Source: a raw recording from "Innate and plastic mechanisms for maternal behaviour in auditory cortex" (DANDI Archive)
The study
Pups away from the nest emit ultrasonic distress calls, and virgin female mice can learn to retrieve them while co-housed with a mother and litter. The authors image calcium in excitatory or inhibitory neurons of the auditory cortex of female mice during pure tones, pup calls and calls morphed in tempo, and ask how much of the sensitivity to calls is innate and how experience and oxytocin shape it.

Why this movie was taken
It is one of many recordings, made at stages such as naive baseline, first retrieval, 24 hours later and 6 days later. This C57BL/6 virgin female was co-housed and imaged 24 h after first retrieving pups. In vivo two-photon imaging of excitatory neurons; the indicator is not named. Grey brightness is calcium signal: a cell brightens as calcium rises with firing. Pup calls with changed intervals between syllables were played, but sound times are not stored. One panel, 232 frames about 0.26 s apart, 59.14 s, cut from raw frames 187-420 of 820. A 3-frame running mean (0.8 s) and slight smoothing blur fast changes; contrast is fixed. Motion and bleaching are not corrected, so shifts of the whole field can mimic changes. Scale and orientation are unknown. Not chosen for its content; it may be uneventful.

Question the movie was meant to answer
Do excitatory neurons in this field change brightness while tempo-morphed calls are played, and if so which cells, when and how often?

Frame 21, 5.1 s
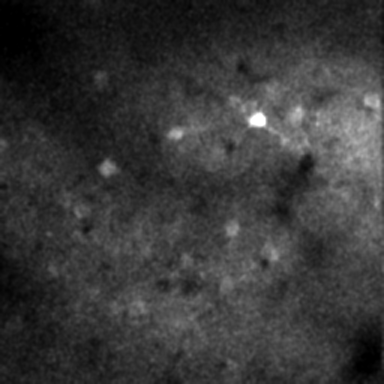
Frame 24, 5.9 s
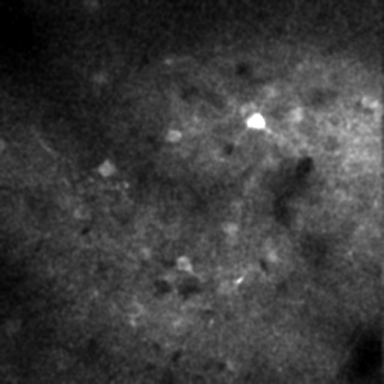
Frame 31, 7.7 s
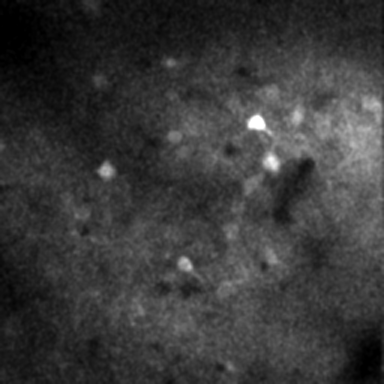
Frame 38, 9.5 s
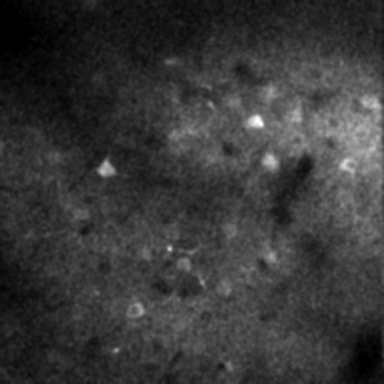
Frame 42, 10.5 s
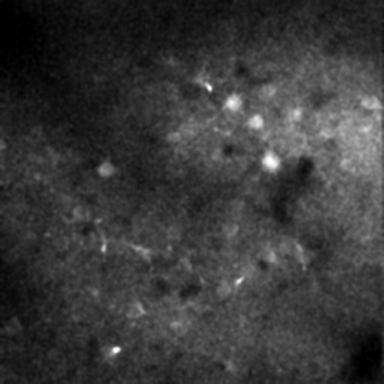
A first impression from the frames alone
One neuron bursts on almost every cycle of a roughly 10 s schedule while its neighbours do not. Frames and notes: six burst onsets near 4.1, 13.8, 25, 34.4, 45.6 and 54.8 s, while most other somata fire sporadically. The summary comparison found the same cell locked to a 10.24 s cycle, counted from recording start, in two further recordings, one of them with prototypical calls. Inference: the cell follows the sound schedule or a cue tied to it, reliably across call types. Such a lone dependable responder among sparse, unreliable neighbours could be innate or could have been recruited by co-housing and retrieval.

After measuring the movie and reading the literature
One auditory neuron fires on every 10-second cycle
In a mouse that had recently learned to retrieve pups, one auditory-cortex neuron lit up near the same point of all 18 examined 10.24-second cycles across three recordings; a second, weaker neuron shared the rhythm, and without sound times we cannot prove that the calls drove it.

What cannot be shown comes first. No sound log, silent session, non-call sound, naive or 6-day session was available, so the cause of the rhythm and its origin are untested.

What is seen is clear. One triangular excitatory neuron brightens near the same point of a 40-frame (10.24 s) cycle on 6 of 6 cycles in the main movie and 18 of 18 over three recordings of the same mouse. Outside that point, comparable rises occur in only 2/27, 0/27 and 2/27 windows. The brightening is confined to the soma and a process, while motion and global brightness do not follow the cycle. The running mean, smoothing and clipping in the display blur onsets by about a frame and flatten peaks; they cannot make one soma cycle.

Is this a schedule or a private rhythm? Within any one movie, a pacemaker with the cell's own jitter is not rejected (p=0.095, 0.205, 0.115). The case rests on comparison between recordings. Mean onset phases counted from recording start are 3.5, 2.5 and 1.3 frames (p=0.008 for independent starts). File lengths are whole numbers of 40-frame blocks plus 20 (arithmetic). One ROI of 42 in another mouse, NV36, responds at phases 0-1 on 4 of 5 cycles, although the other NV36 movie and the M001 movie have no ROI passing correction. I infer locking to the trial schedule, and most likely to the sound. A click or an arousal event tied to the trial is not excluded.

The first reader's interpretation needs narrowing. The cell is not alone: a second soma rises on 15 of 18 cycles, usually weakly, and in the main movie with scattered timing and 7/27 off-cycle rises. Seven active neighbours rise on at most 2 of 6 cycles in the main movie, one on 3 of 6 elsewhere. Pooled activity shows no clear cycle. So locked cells are sparse in this field. The same cell locks in recordings labelled prototypical and tempo-morphed, but plain sound-onset responsiveness would do that too. Innate versus recruited cannot be addressed.

In the main movie onsets split into phases 2-3 (four) and 6 (two). The session name lists two calls, so latency might depend on the call; six cycles cannot decide it.

The source paper could not be opened; its abstract reports population broadening of tempo tuning. The nearest paper opened, PMC7459331, already describes sparse auditory-cortex neurons that burst reliably to a trained sound. What remains new is the pup-call setting and the recurrence of one cell across recordings.

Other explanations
1. Private ~10 s rhythm (about 4%). For: pacemaker null not rejected in any single movie (p=0.095-0.205). Against: start phase agrees across three recordings (p=0.008), the period equals the block length implied by file sizes, and an NV36 ROI has a similar phase. The alternating intervals in the main movie (39, 44, 36, 44, 36; lag-1 r=-0.95) also argue against it, but rest on four pairs.

2. Motion, focus, optical or processing artefact (about 1%). The 3-frame running mean and 0.9 px smoothing spread an onset by about a frame and cannot create a 40-frame cycle in one soma; the excerpt is continuous and starts at a different trial phase in each file. Motion and global brightness are not locked. Shifts up to 8 px in rec_15981106 do not match onsets.

3. Another trial-locked event such as an equipment click, arousal or movement (about 10%). Behaviour and sound times are absent; image motion is not locked. Not excluded.

4. Plain sound-onset responsiveness without call selectivity. Fully compatible and at least as likely as call selectivity; no other sound was available.

5. Selection of the best of about 50 ROIs. Against: p=0.003-0.004 in the main movie, and the same cell at p=0.001 in two further recordings.

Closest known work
Nearest opened: PMC7459331 (selected passages read). In mouse auditory cortex L2/3, about 5% of neurons burst reliably trial by trial to a trained sound, and rarely so in untrained mice. Same: a sparse, reliable burster among weak neighbours. Differs: reward-trained noise and chords, known sound times, electrophysiology, naive controls. Left as new: only the setting (playback of pup calls after co-housing) and recurrence of one cell over three recordings with two call sets.

PMC7677212, source paper: not openable; abstract in a check, population tempo tuning from the same data.

PMC5830453 (abstract only): natural-sound responses in auditory cortex can be sparse and vary between neighbours; maternal plasticity of USV coding by Fos tagging.

PMC8387235 (passages read) and PMC13321355 (passages read): co-housing, oxytocin and brain-wide responses; no matching single-cell result in the passages read.

PMC13431271 (abstract only): auditory cortex activity during pup contact in freely behaving mothers; different setting.

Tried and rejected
- Population locking: pooled onsets give R=0.03-0.26 at 40 frames in the six movies; no clear population rhythm.
- The automatic ring-subtracted detector missed the saturated main-movie cell but flagged the same cell in the other two movies; a direct soma trace recovered it.
- Pacemaker null: not rejected within single movies, so regularity alone is not used as proof.
- Trial-locked movement: not seen.
- 'Lone' responder: rejected; a second soma rises on 15 of 18 cycles, strongly on few.
- Other weak ROIs pass FDR, e.g. main (x171, y277) and rec_15981104 (x328, y124) and (x295, y76); small amplitudes, not relied on.
- M001 cell (x194, y122): 4 of 5 cycles, p=0.011, fails correction; NV36 rec_15980939 candidate 0 of 5.
- A check's off-phase control spilled into the next trial; replaced by a check.
- Searches found no paper with this exact case.

